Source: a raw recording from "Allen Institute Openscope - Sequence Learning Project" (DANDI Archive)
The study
Head-fixed mice on a running wheel passively watch three 2 s natural movie clips (A, B, C) while two-photon microscopy images four visual cortical areas at two depths each. Random-order sessions come before and after training with the fixed sequence A-B-C. The study asks whether cortical neurons come to predict a learned sequence, and whether this is common to several areas.

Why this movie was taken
It is one excerpt of many, not chosen for its content, from a random-order session after 3 recorded training sessions. Awake male mouse, 103 days old, Cux2-CreERT2;Camk2a-tTA;Ai93(TITL-GCaMP6f); primary visual cortex, 263 µm deep, 17 min into the session. GCaMP6f in upper-layer excitatory neurons brightens when a cell fires. Left: fluorescence. Right: dF/F against each pixel's median in this clip, 0% black to +33% white, extra smoothing; flickering speckle is noise. 142 frames, about 0.42 s apart (4 raw frames averaged), 0 to 59.32 s; 1.21 µm pixels; motion-corrected. Stimuli back to back; onsets (s): A -1.2, 0.8, 6.8, 12.8, 20.8, 34.8, 44.8; B 2.8, 18.8, 24.8, 36.8, 40.8, 48.8, 50.8; C 8.8, 10.8, 16.8, 22.8, 26.8, 30.8, 32.8, 42.8, 52.8, 56.8, 58.8; grey 4.8, 14.8, 28.8, 38.8, 46.8, 54.8. Running speed 0 throughout.

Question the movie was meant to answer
Does fluorescence change in the field during the clips and grey screens, where and when, and does any change relate to stimulus identity or order?

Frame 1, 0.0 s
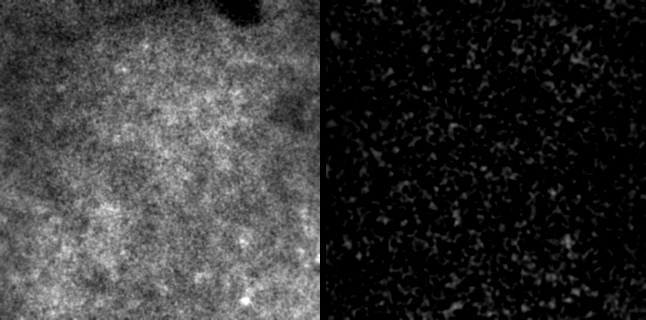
This is a patch of primary visual cortex about 263 µm down, probably deep layer 2/3, where Cux2-lineage excitatory neurons carry GCaMP6f. These pyramidal cells receive visual drive from layer 4 and from their neighbours, while local inhibition and feedback from higher areas keep their firing sparse. When a cell spikes, calcium enters through voltage-gated channels and binds GCaMP6f. Fluorescence rises within about a tenth of a second and decays over several tenths or more, so each 0.42 s frame sums recent spikes and cannot time them individually. The experiment asks whether cells respond to particular clips, or to their order after A-B-C training, here with the clips shuffled.

The mouse is stationary and 1.2 s into clip A. The population looks mostly quiet: dF/F is largely speckle, with no widespread rise. One slightly stronger patch overlies a bright spot, possibly a weakly active cell, but a single frame cannot separate it from noise. Diffuse baseline signal probably comes from packed dendrites and axons as well as dim somata. The few compact bright spots may be cell bodies with high resting calcium or more indicator. The sharply dark gap at the tissue edge is probably a blood vessel, which contains no GCaMP.

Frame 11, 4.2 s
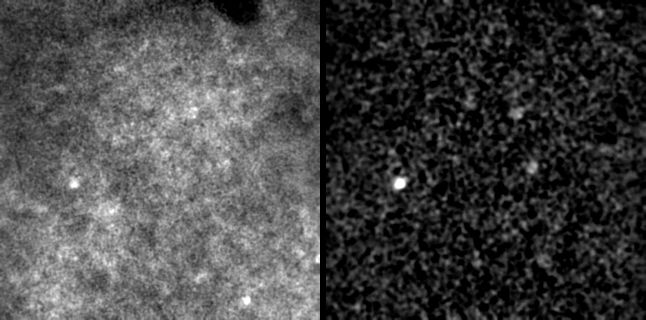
Firing is sparse and passes between individual cells rather than sweeping the patch. An upper-field soma brightens 1.6 s into the first clip A (0.4 s) and weakly at about the same point of the second (2.5 s), a first hint of scene-locked firing. Near 0.8 s, as one A gives way to the next, a soma near the field's lower corner and another high in the field brighten. The corner cell is weaker by 1.3 s and gone by 2.1 s, as expected if a brief burst ends and calcium is pumped out while GCaMP6f releases it. Averaging cannot tell whether the first clip's end or the second's start drove it.

A soma below the vessel rises 1.0 s into clip B. About 1.4 s in, a different cell brightens strongly, having been at baseline at 3.4 s; two fainter patches may be weakly active neighbours. Scenes in B could match these receptive fields, but spontaneous firing is equally possible after one presentation. Field-wide dF/F sinks to about -4% midway through A and reaches about +3.5% late in B. The tissue stays aligned, so neuropil activity or stray screen light is likelier than movement.

The spot suspected at 0.0 s has faded, favouring weak transient activity. The persistently bright spot below it shows little dF/F, so its brightness is mostly baseline.

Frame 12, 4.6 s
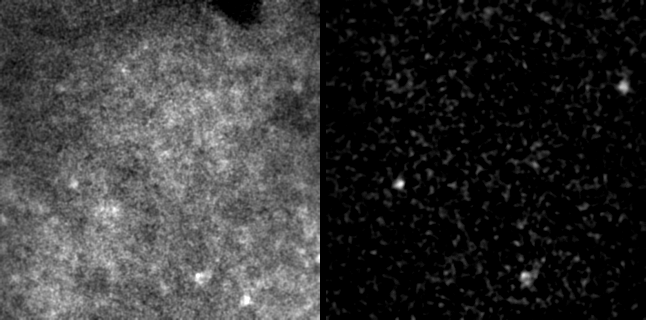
Activity passes to other single cells as clip B ends. The cell that fired at 4.2 s is dimmer but still above baseline, as expected if its burst has stopped and calcium is being cleared while GCaMP6f slowly releases it. Meanwhile two well-separated somata brighten: one near the field's side edge, below the level of the vessel, and one low in the field, about 65 µm from the persistently bright spot. Both rise while the field-wide dF/F falls, so a shared brightness shift cannot explain them; each cell probably fired a few spikes. The two faint patches sink to near speckle level, leaving weak activity or noise equally possible.

The new cells may prefer B's final scene, which would fit neurons tuned to different moments of a clip. The averaged frame lies close to the grey onset at 4.8 s, however, so an offset response or spontaneous firing remains possible. The wider drop could be quieter neuropil or less stray light from a darker scene.

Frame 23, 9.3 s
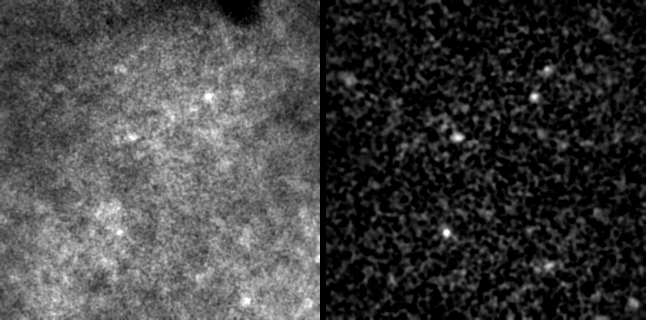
The patch falls quiet under the grey screen, then different cells fire one after another as clips resume. All three cells active at 4.6 s are back in the speckle by 5.5 s, as expected for brief bursts cleared within about a second, and no cell stands out at 6.3 s. Field-wide dF/F is low early in the grey but sinks as far at 8.0 s, midway through A, as it did in the previous A. The level therefore depends on what A shows, not only on whether a clip is on.

Around 6.7 s, a soma above the persistently bright spot brightens strongly, probably from a vigorous burst. Clip A starts at 6.8 s, so averaging leaves onset-driven and spontaneous firing unresolved. At 7.2 s the lower-corner cell fires, as it did when A began at 0.8 s, which favours drive by A's opening. At 8.4 s, 1.6 s into A, the upper-field soma seen late in both earlier As fires again, so it probably prefers A's later scenes.

Half a second into C, at least three separate somata are bright, including one below the vessel, and the late-A cell is not among them. They stand clear of a raised field-wide level, suggesting co-activation by C's opening, but one presentation cannot establish preference.

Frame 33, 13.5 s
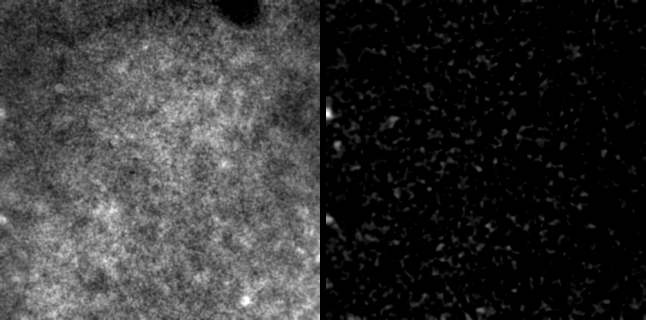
Clip C, shown twice in a row, draws a repeatable sequence of cells from this population, the clearest locking so far. The compact low soma active 0.5 s into the first C fires again, more weakly, 0.6 s into the second. One edge-cut cell fires 0.9 s into the first clip and 1.0 s into the second (9.7, 11.8 s). A second edge-cut cell, about 35 µm away on the same edge, is bright only late in both, at 10.5 and 12.6 s. Two other low somata fire late in the first C and again only weakly in the second. These cells are probably tuned to successive scenes in C, with weaker repeats from adaptation or trial variability.

Other cells do not visibly repeat: the soma below the vessel stays quiet early in the second C, and two adjacent somata are bright only at its end. At 13.0 s the lower-corner cell fires as A begins, for the third A in a row. By 13.5 s the adjacent pair is quiet, the late-C edge cell is fading and another edge cell is bright. Field-wide dF/F drops steeply again in A. Two consecutive presentations of C cannot test learned order.

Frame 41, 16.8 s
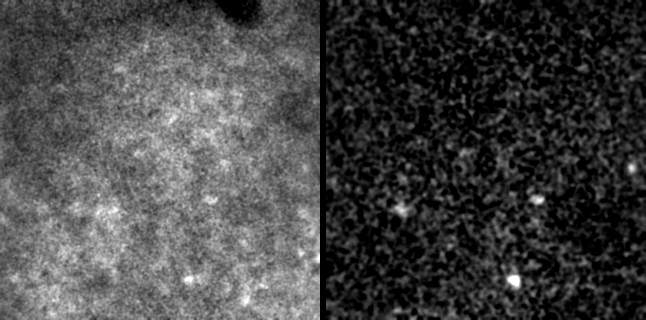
The population stays sparse through the end of A and the grey screen, then several cells fire nearly together as C begins. The edge cell active at 13.5 s has faded by 13.9 s. At 14.7 s, just before A ends, a soma low in the field brightens, then is gone by 15.1 s, consistent with a few spikes. About 0.8 s into the grey, another edge-cut cell brightens and is only faint by 16.4 s. With no clip on screen, its firing was probably spontaneous or a late offset response.

At 16.8 s four separated somata rise abruptly from near speckle at 16.4 s, most strongly one low in the field, close to but distinct from the late-A cell. A shared volley driven by C's opening would fit, but the frame sits at the onset, so firing just before it is possible.

Field-wide dF/F falls to about -4.5% at 14.3 s, 1.5 s into A, lower than at any point in the grey. It has now sunk midway through A three times, so it follows this clip's content rather than simply whether a clip is on. Quieter neuropil could cause it, as could less stray light from a dark scene.

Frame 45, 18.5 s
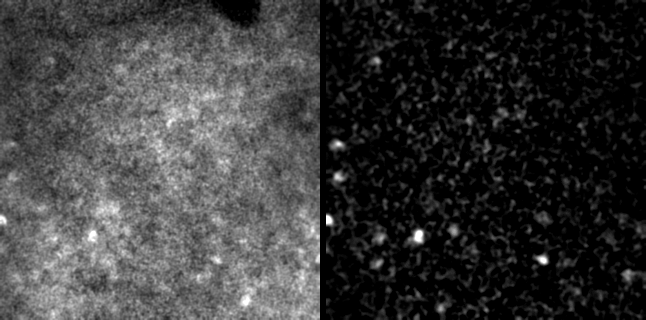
Different cells take over as clip C unfolds, in much the same order as in its first two showings, as expected if successive scenes engage neurons with different receptive fields. Three of the four somata active at C's onset are back in the speckle by 17.2 s, and the low one is fading, so their firing was brief. About 0.4 s into C a soma in mid-field fires strongly. A short extension beside it may be a proximal dendrite filling with calcium. It stays bright at 17.7 s, fades by 18.1 s and is gone by 18.5 s, probably a longer burst.

At 17.7 s, 0.9 s into C, the mid-C edge cell fires for the third time at this point. By 18.5 s it is quiet and the late-C edge cell farther up the same edge is bright, again for the third time. Two low somata bright at 18.5 s also fired late in the first C. This C followed grey, whereas the earlier ones followed A and C, so the responses depend on the clip more than on what preceded it.

Field-wide dF/F falls from about +3.5% to 0 while these late-C somata rise, so a shared brightness change cannot explain them.

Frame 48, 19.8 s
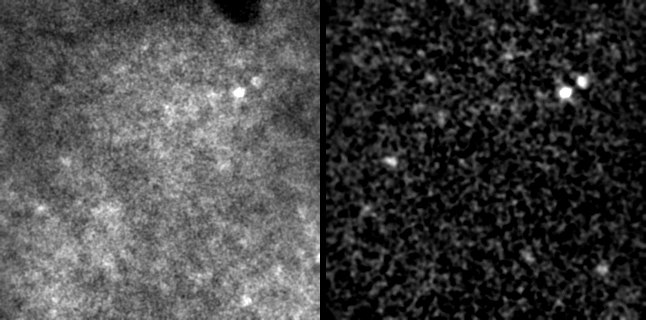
The population falls quiet as C gives way to B, then a different small group fires mid-clip. The somata bright at 18.5 s have almost all sunk into the speckle by 18.9 s, just after the switch, and no soma stands out at 19.4 s. Such a fast fall suggests that each fired only a few spikes. B's onset evokes no obvious shared volley here, unlike the abrupt rise near the last C onset.

About 1.0 s into B, two neighbouring somata below the vessel brighten strongly together, with a weaker soma on the opposite side. One of the pair also fired at 3.8 s, 1.0 s into the first B, so it may be tuned to this moment of the clip; its neighbour did not. Field-wide dF/F rises too, as in the first B, but the pair far exceeds it. In mouse V1, neighbours often differ in tuning, yet cells with similar tuning connect preferentially (PMC11981947), so common input or mutual excitation could link the pair; coincidental firing remains possible. Two presentations are too few to establish preference.

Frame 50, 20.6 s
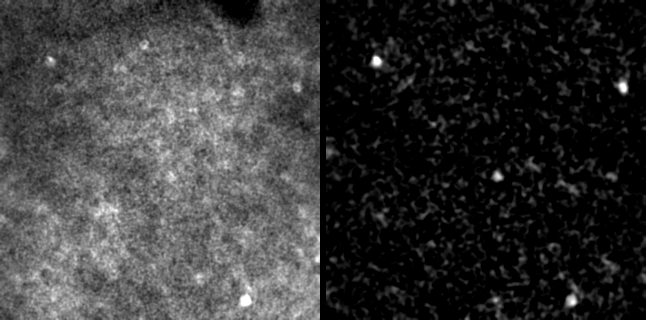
The population keeps handing activity to different cells as B runs to its end, perhaps because each scene engages other receptive fields. The neighbouring pair did not fade in step: one soma was still clear at 20.2 s while the other was nearly gone, and both are quiet by 20.6 s. Closely timed firing therefore need not mean equal spike output. Another soma peaks 1.4 s into B and is faint one frame later, whereas one on the opposite side strengthens from 20.2 to 20.6 s, suggesting further spikes.

At 20.6 s a soma near the side edge, one in mid-field and the persistently bright spot itself also rise, although field-wide dF/F falls. The bright spot is therefore probably a cell that can fire, not just static fluorescence. The side-edge soma is the one active at 4.6 s, also 1.8 s into B, and gives a first hint of late-B locking. The low cell that accompanied it then stays silent now. Because A begins at 20.8 s, an onset response is still possible, and two presentations show neither preference nor learned order.

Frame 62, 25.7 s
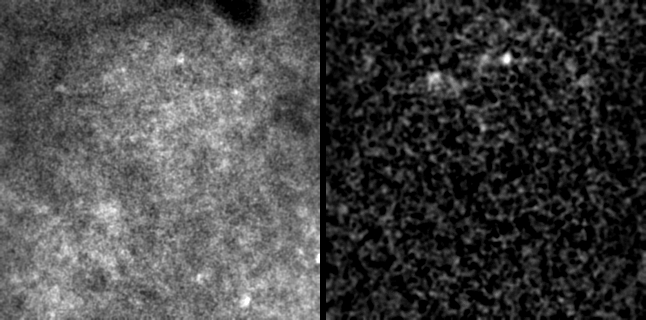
The patch falls nearly silent during A, then cells rejoin through C and into B. As A starts, the lower-corner cell fires for the fourth A in a row (21.0 s). All four somata active at 20.6 s have faded or nearly faded by 21.5 s, when only a modest soma below the vessel stands out, and by 22.3 s none does. Field-wide dF/F is again about -3% midway through A.

In C the earlier sequence returns. The small low soma that fired early in the first two Cs brightens 0.3 s in. The mid-C edge cell then fires strongly at 23.6 and 24.0 s and is gone by 24.8 s, while the late-C edge cell stays silent this time. Timing is therefore repeatable for each cell, but response strength is not, as reported for natural movies in mouse V1 (PMC8397750).

At the C-to-B switch, a soma at the bottom of the field and several above mid-field rise together; onset drive and C's last scene cannot be separated. By 25.7 s the bottom cell is quiet and the strongest upper one faint, while another upper-field soma fires brightly. A broader patch nearby persists, perhaps a soma out of focus or active neuropil. These cells lie well away from the pair seen 1 s into the previous B, so a different group is active.

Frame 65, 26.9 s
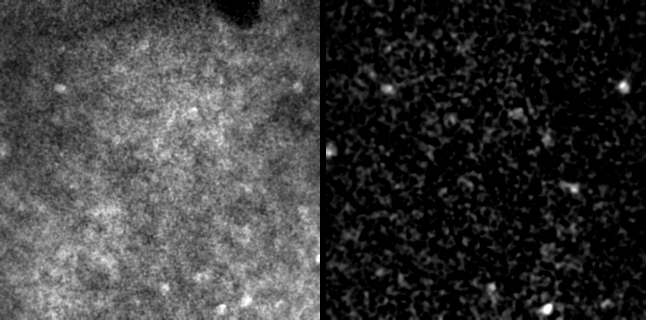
The population passes activity through successive small groups as B ends, and some of the cells repeat from earlier Bs. The upper soma bright at 25.7 s is still up at 26.1 s, 1.3 s into B. By then a close neighbour and two distant cells also fire strongly. One distant cell, below the vessel, is one of the pair seen at 19.8 s and has now fired about 1.0-1.3 s into all three Bs, so a mid-B scene probably drives it. It is gone by 26.5 s. The other, near the side edge opposite the vessel, stays bright until 26.5 s, probably after more spikes, and is quiet by 26.9 s. At 26.5 s the cell that fired strongly at 4.2 s is bright again, also late in B, though it was silent in the second B.

At 26.9 s several separated somata rise together while field-wide dF/F is low. The one near the side edge by the vessel is the cell bright at 4.6 and 20.6 s. It now fires near the end of B whether grey, A or C follows, which favours B's closing scene over a particular order. A bright low soma about 30 µm from the persistently bright spot is a new cell, not a repeat. This frame falls at C's onset, so an onset volley remains possible for the others.

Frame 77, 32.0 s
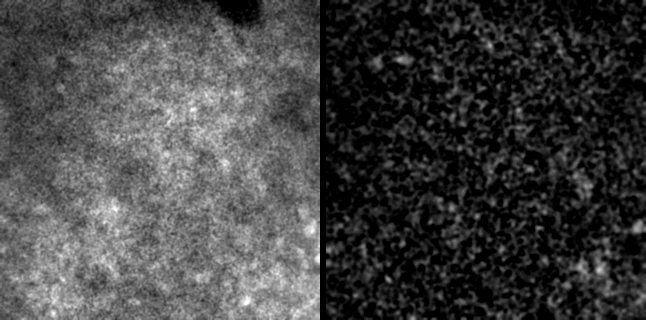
The population runs through its C sequence, goes silent under the grey, and returns only weakly when C restarts. The cells bright at 26.9 s are quiet by 27.8 s, 1.0 s into C. The mid-field soma that fired strongly at 17.2-17.7 s, in an earlier C, is then bright again, and the mid-C edge cell is weaker. By 28.6 s both have faded, and a low soma, one near the side edge and the late-C edge cell are bright. The low soma also fired late in the first and third Cs. So several cells keep their place in the clip, although this C followed B and the earlier ones followed A, C or grey.

No soma stands out at 29.4 or 30.3 s, consistent with lost visual drive and cleared calcium. Field-wide dF/F stays low in the grey, but it had already fallen to about -2.4% at 28.2 s, late in C.

In the next C the early and mid-clip responses are weak: at 31.1 s only a small mid-field spot rises, and at 32.0 s only faint patches do, with little from the mid-field soma or mid-C edge cell. Tuning to a scene therefore does not guarantee a response on each showing.

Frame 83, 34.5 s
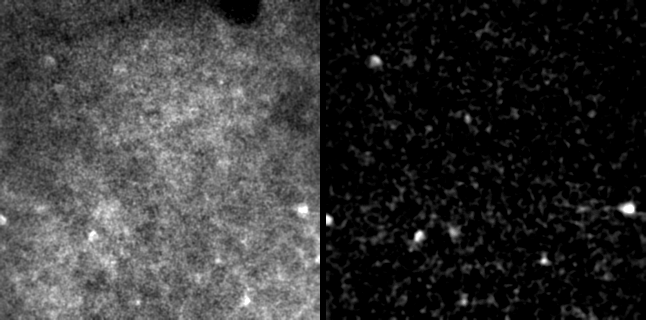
The population replays its C sequence when C runs twice in a row, late cells in both and early cells in the second. A low soma brightens 1.6 s into the first C, is faint by 33.7 s and is bright again at 34.5 s, 1.7 s into the second. The late-C edge cell and a soma on the same side, closer to the vessel's level, follow suit, faint late in the first clip and clear in the second. Another low soma joins late in both. In the second C the early low soma fires 0.4 s in (33.2 s) and the mid-C edge cell 0.9 s in (33.7 s), each at its usual point. These cells are probably tuned to successive scenes of C, with spike output varying between trials.

A strong burst by a soma near the bottom of the field spans the C-to-C switch and fades over about 0.8 s. Onset drive, the last scene and spontaneous firing cannot be separated.

The brightest cell at 34.5 s, near the opposite edge, is absent at 32.4 s but was bright at 28.6 s, also late in C. Field-wide dF/F is low at 34.5 s, so no shared rise explains the repeats, but repeated C alone cannot test learned order.

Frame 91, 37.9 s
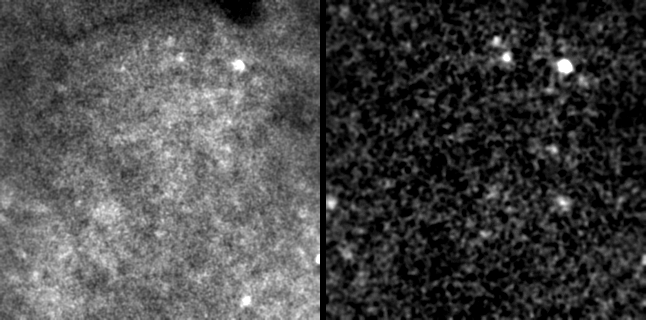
The population goes quiet through the middle of clip A, then re-engages as B unfolds, as it did in the earlier A at 20.8 s. As C gives way to A, the low soma drops out at once, while a soma at the bottom of the field fires strongly. The brightest late-C cell stays up at 34.9 s and fades over more than a second, probably after a longer burst. No strong soma remains at 35.8 or 36.2 s, and field-wide dF/F makes its usual mid-A dip. The lower-corner cell that opened the four earlier As is silent. Late in A, at 36.6 s, the bottom cell flares modestly and the upper-field soma seen late in three earlier As fires again, supporting its preference for A's later scenes.

A soma right of mid-field is bright at B's onset (37.0 s), and three somata are up 0.6 s into B. By 1.1 s a soma below the vessel is firing vigorously, though it was silent in earlier Bs, and two adjacent upper cells have joined. One of those two fired at this stage of the previous B. The cell that had marked mid-B three times is now weak. Thus mid-B drives this neighbourhood repeatedly, but the participating cells change. B follows A here, the trained order, yet similar activity followed C, so order seems unnecessary.

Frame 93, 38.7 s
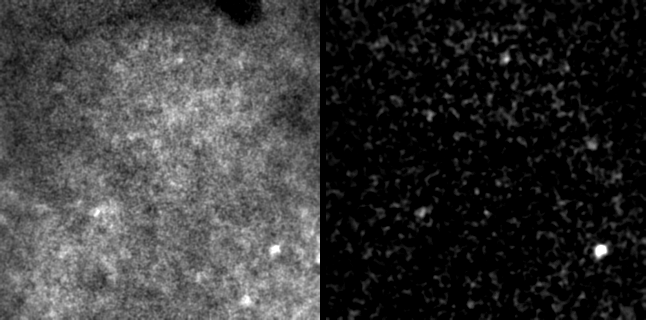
The population moves on as B nears its end: the mid-B group drops out, a scattered set fires briefly, and one cell then fires alone. The soma below the vessel, vigorous at 37.9 s, is only faint by 38.3 s and nearly gone by 38.7 s, as expected if spiking stopped. One of its two adjacent upper companions lasts longer, still weakly visible at 38.7 s, so cells that rise together again decay differently.

At 38.3 s several separated somata brighten modestly and mostly sink within one frame, probably after a few spikes each. A lower soma on the vessel's side of the field is faint then but strong at 38.7 s, 1.9 s into B, suggesting a burst. It did not fire in earlier Bs, and the side-edge cell that marked the end of three Bs is silent, so late-B responses are unreliable from one showing to the next.

Field-wide dF/F falls sharply just before the grey screen, as it has at the end of every B so far. B's closing scene, rather than loss of the clip, therefore starts the fall, through quieter neuropil or less stray screen light.

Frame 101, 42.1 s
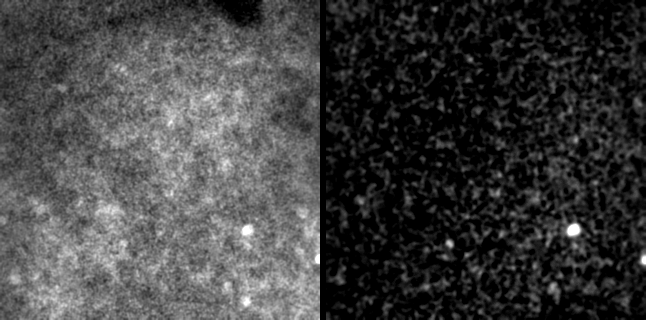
This time the grey screen does not keep the population silent: three spots fire strongly before any clip returns. The late-B soma has faded to a trace by 39.1 s. At 40.0 s, 1.2 s into the grey, a cell on the vessel's side of mid-field rises, well below the mid-B soma that was fading at 38.7 s. By 40.4 s it is bright, joined by two linked spots near the opposite side edge, perhaps neighbouring somata or one cell with an active dendrite. All stay bright at 40.8 s and are faint by 41.7 s, probably after sustained bursts. This is too late for a simple offset response, so spontaneous activity is likeliest; anticipation of the next clip cannot be tested from one event.

At 41.7 s, 0.9 s into B, the upper-field cells seen in the last three Bs are missing, so mid-B responses are not guaranteed. By 42.1 s a low soma and an edge-cut cell fire strongly instead, as field-wide dF/F climbs. The low soma is the one that burst at 6.7 s, as grey gave way to A, so it shows no B preference. The edge-cut cell was weakly active at the same point of the previous B.

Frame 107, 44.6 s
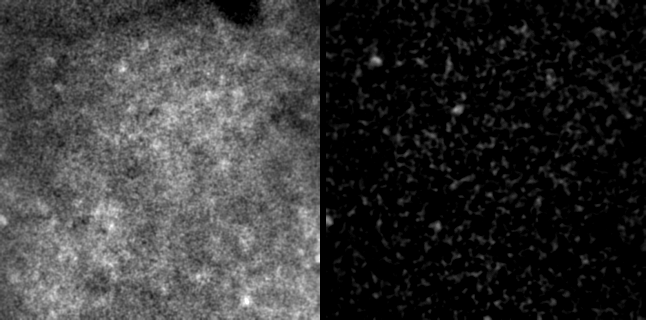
The population falls nearly silent across the switch from B to C, and the sequence of cells that marked earlier Cs is almost absent. The strong low soma from 42.1 s is much dimmer at 42.5 s and only a trace at 42.9 s, as expected when spiking stops and calcium is cleared; the edge-cut cell drops out within one frame. No late-B cell from earlier showings appears at 42.5 or 42.9 s. C's onset draws no volley either, although B-to-C is a trained transition.

About 1.0 s into C, a soma low in the field, on the opposite side from the fading cell, brightens abruptly. It stays bright at 44.2 s and is faint by 44.6 s, probably after a multi-spike burst. It lies about 10 µm from the early-C soma but peaks later and appears to be a separate cell. At 44.6 s two upper-field somata rise modestly and the late-C edge cell is faint.

The early-C soma, mid-C edge cell and low late-C somata all stay near baseline. Their baseline structure is unchanged, so loss of focus is unlikely. Adaptation to repeated C or a change in brain state could have lowered their gain, and the movie cannot separate these.

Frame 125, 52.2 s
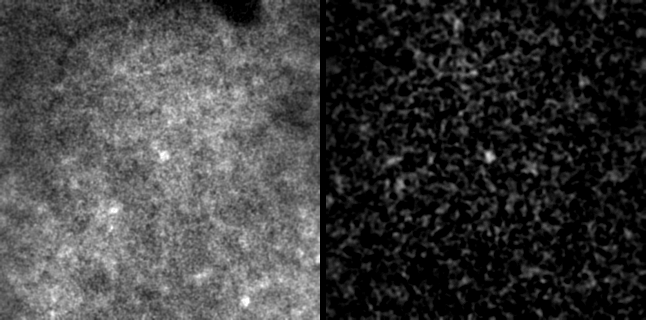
The population fires sparsely through A and B and falls almost silent in the grey between them. The lower-corner cell does not open this A, nor does the upper-field soma mark its end. An edge-cut cell flashes at 45.0 s, and a bottom soma fires strongly at 45.4 s, 0.6 s into A; this is the soma bright at 26.9 s. The two upper-field somata and the edge-cut spot from 44.6 s are gone 1.1 s into A, leaving one compact, low spot that probably marks a weakly active soma. No soma stands out at 47.1 or 48.4 s under grey.

In the first B a mid-field soma fires at 50.1 s. The soma below the vessel that marked earlier Bs is faint then and clearer at 51.7 s, 0.9 s into the second B, so it still prefers mid-B, though more weakly than at 26.1 s. At 52.2 s a mid-field soma is bright, with fainter patches nearby. It lies well away from the strong cell of 4.2 s, so it is not that cell repeating.

Field-wide dF/F dips in A, stays low through the grey and rises in each B, as in earlier presentations, so this shared signal stays locked to the clips while somatic firing is sparse.

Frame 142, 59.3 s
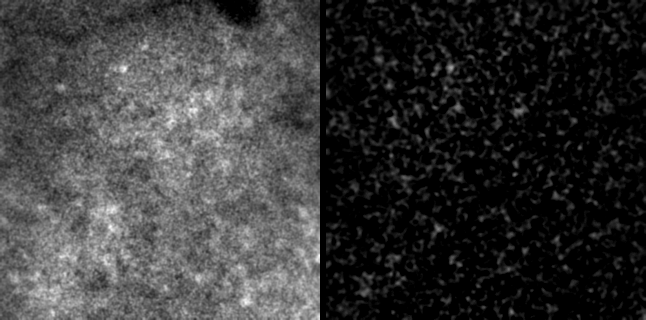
The population regains some clip-linked firing through C, grey and repeated C, then falls almost quiet as the movie ends. About 0.6 s into the first C, the mid-field soma that marked earlier Cs fires strongly again, with a weaker soma above it. The mid-C edge cell is weak and the late-C edge cell silent. The low soma that fired 1.0 s into the previous C joins at 53.9 s, at the same point. By 54.7 s the mid-field cell has faded, and a cell cut by the opposite edge is bright; it also fired in B and A, so it is not C-locked.

A cell beside the vessel brightens 0.7 s into grey and stays very bright from 56.0 to 56.8 s, a sustained burst. With the screen grey, spontaneous firing is likely. Two other somata are bright at 56.8 s, but this falls on C's onset, so the cause is unresolved.

Two low neighbours fire 0.8-1.3 s into that C, one of them for the third C in a row, and the late-C edge cell returns weakly at 58.5 s. Both neighbours are gone by 59.3 s, when only faint patches remain. The C sequence has partly changed membership rather than vanished. Learned order remains untested.

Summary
Upper-layer excitatory neurons in this V1 patch respond sparsely, and small groups of scattered somata take turns as each clip unfolds. When a cell fires, calcium enters and GCaMP6f brightens, then dims as calcium is cleared, here usually within about a second. Clip C recruits much the same order of cells in most of its showings from 8.8 to 34.8 s: a low soma about 0.4 s in, an edge-cut cell and a mid-field soma near 0.9 s, then a second edge-cut cell and low somata in the last half second. From 42.8 s this sequence largely drops out, with a partial return at 53.4 and 58.5 s. Visible firing is rarer from about 42 to 53 s. Several grey screens quiet the population (6.3, 29.4–30.3, 47.1–48.4 s), but strong bursts occur in grey at 40.0–40.8 and 55.5–56.8 s. The mouse does not run.

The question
Mostly answered for identity. Single somata brighten across the field during clips, and less often in grey, and their timing relates to which clip is shown. The same mid-C edge cell fires at 9.7, 11.8, 17.7, 23.6, 27.8 and 33.7 s, and the late-C edge cell at 10.5, 12.6, 18.5, 28.6 and 34.5 s. A soma below the vessel marks mid-B (3.8, 19.8, 26.1 s, weaker at 37.9, 50.1 and 51.7 s), a corner cell fires at the start of four of six As, and an upper-field cell late in several As. Shuffling the clip labels 2,000 times never matched the repeatability of 70 candidate spots; 14 passed p < 0.01, where about one is expected. At matching positions, a late-B cell shows the same preference in a recording five days later and an early-C cell in training two days earlier, though identity across days is probable, not certain. Order is not answered. C cells responded whether A, B, C or grey came before, and there is no pre-training comparison.

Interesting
1. The C sequence weakens late. Seven C-locked cells average 14–27% dF/F in the seven Cs up to 32.8 s, but 3–9% in the last three, without visible drift or loss of sharpness. The cells were chosen for their locking, so the size is approximate. Spike episodes in V1 are known to keep their timing while their gain changes, there over weeks (PMC8397750). Adaptation or a state change is a guess; pupil tracking and the whole session would test it.

2. Adjacent somata sometimes rise together but fade separately (19.8–20.2, 37.9–38.7 s). Similarly tuned V1 cells connect preferentially (PMC11981947), but shared wiring here is a guess. Noise correlations over many repeats, then paired recordings, would test it.

3. Sustained bursts begin 1.2 s into grey (40.0 s) and build 0.7–1.2 s into another (55.5–56.0 s), late for a simple offset response. They could be spontaneous or reactivate clip-driven groups. Comparing grey-screen groups with clip-evoked ones, before and after training, would test reactivation.

4. Field-wide dF/F follows the clips closely: it dips in the middle of all six As, peaks 1–1.5 s into all seven Bs, is usually high early in C and stays low for most of each grey. The change scales with tissue brightness, as neuropil would, but a smaller part appears inside the vessel, and other mice and areas show a similar course. Stray screen light may therefore contribute; recording with the screen on and the eye covered would separate them.

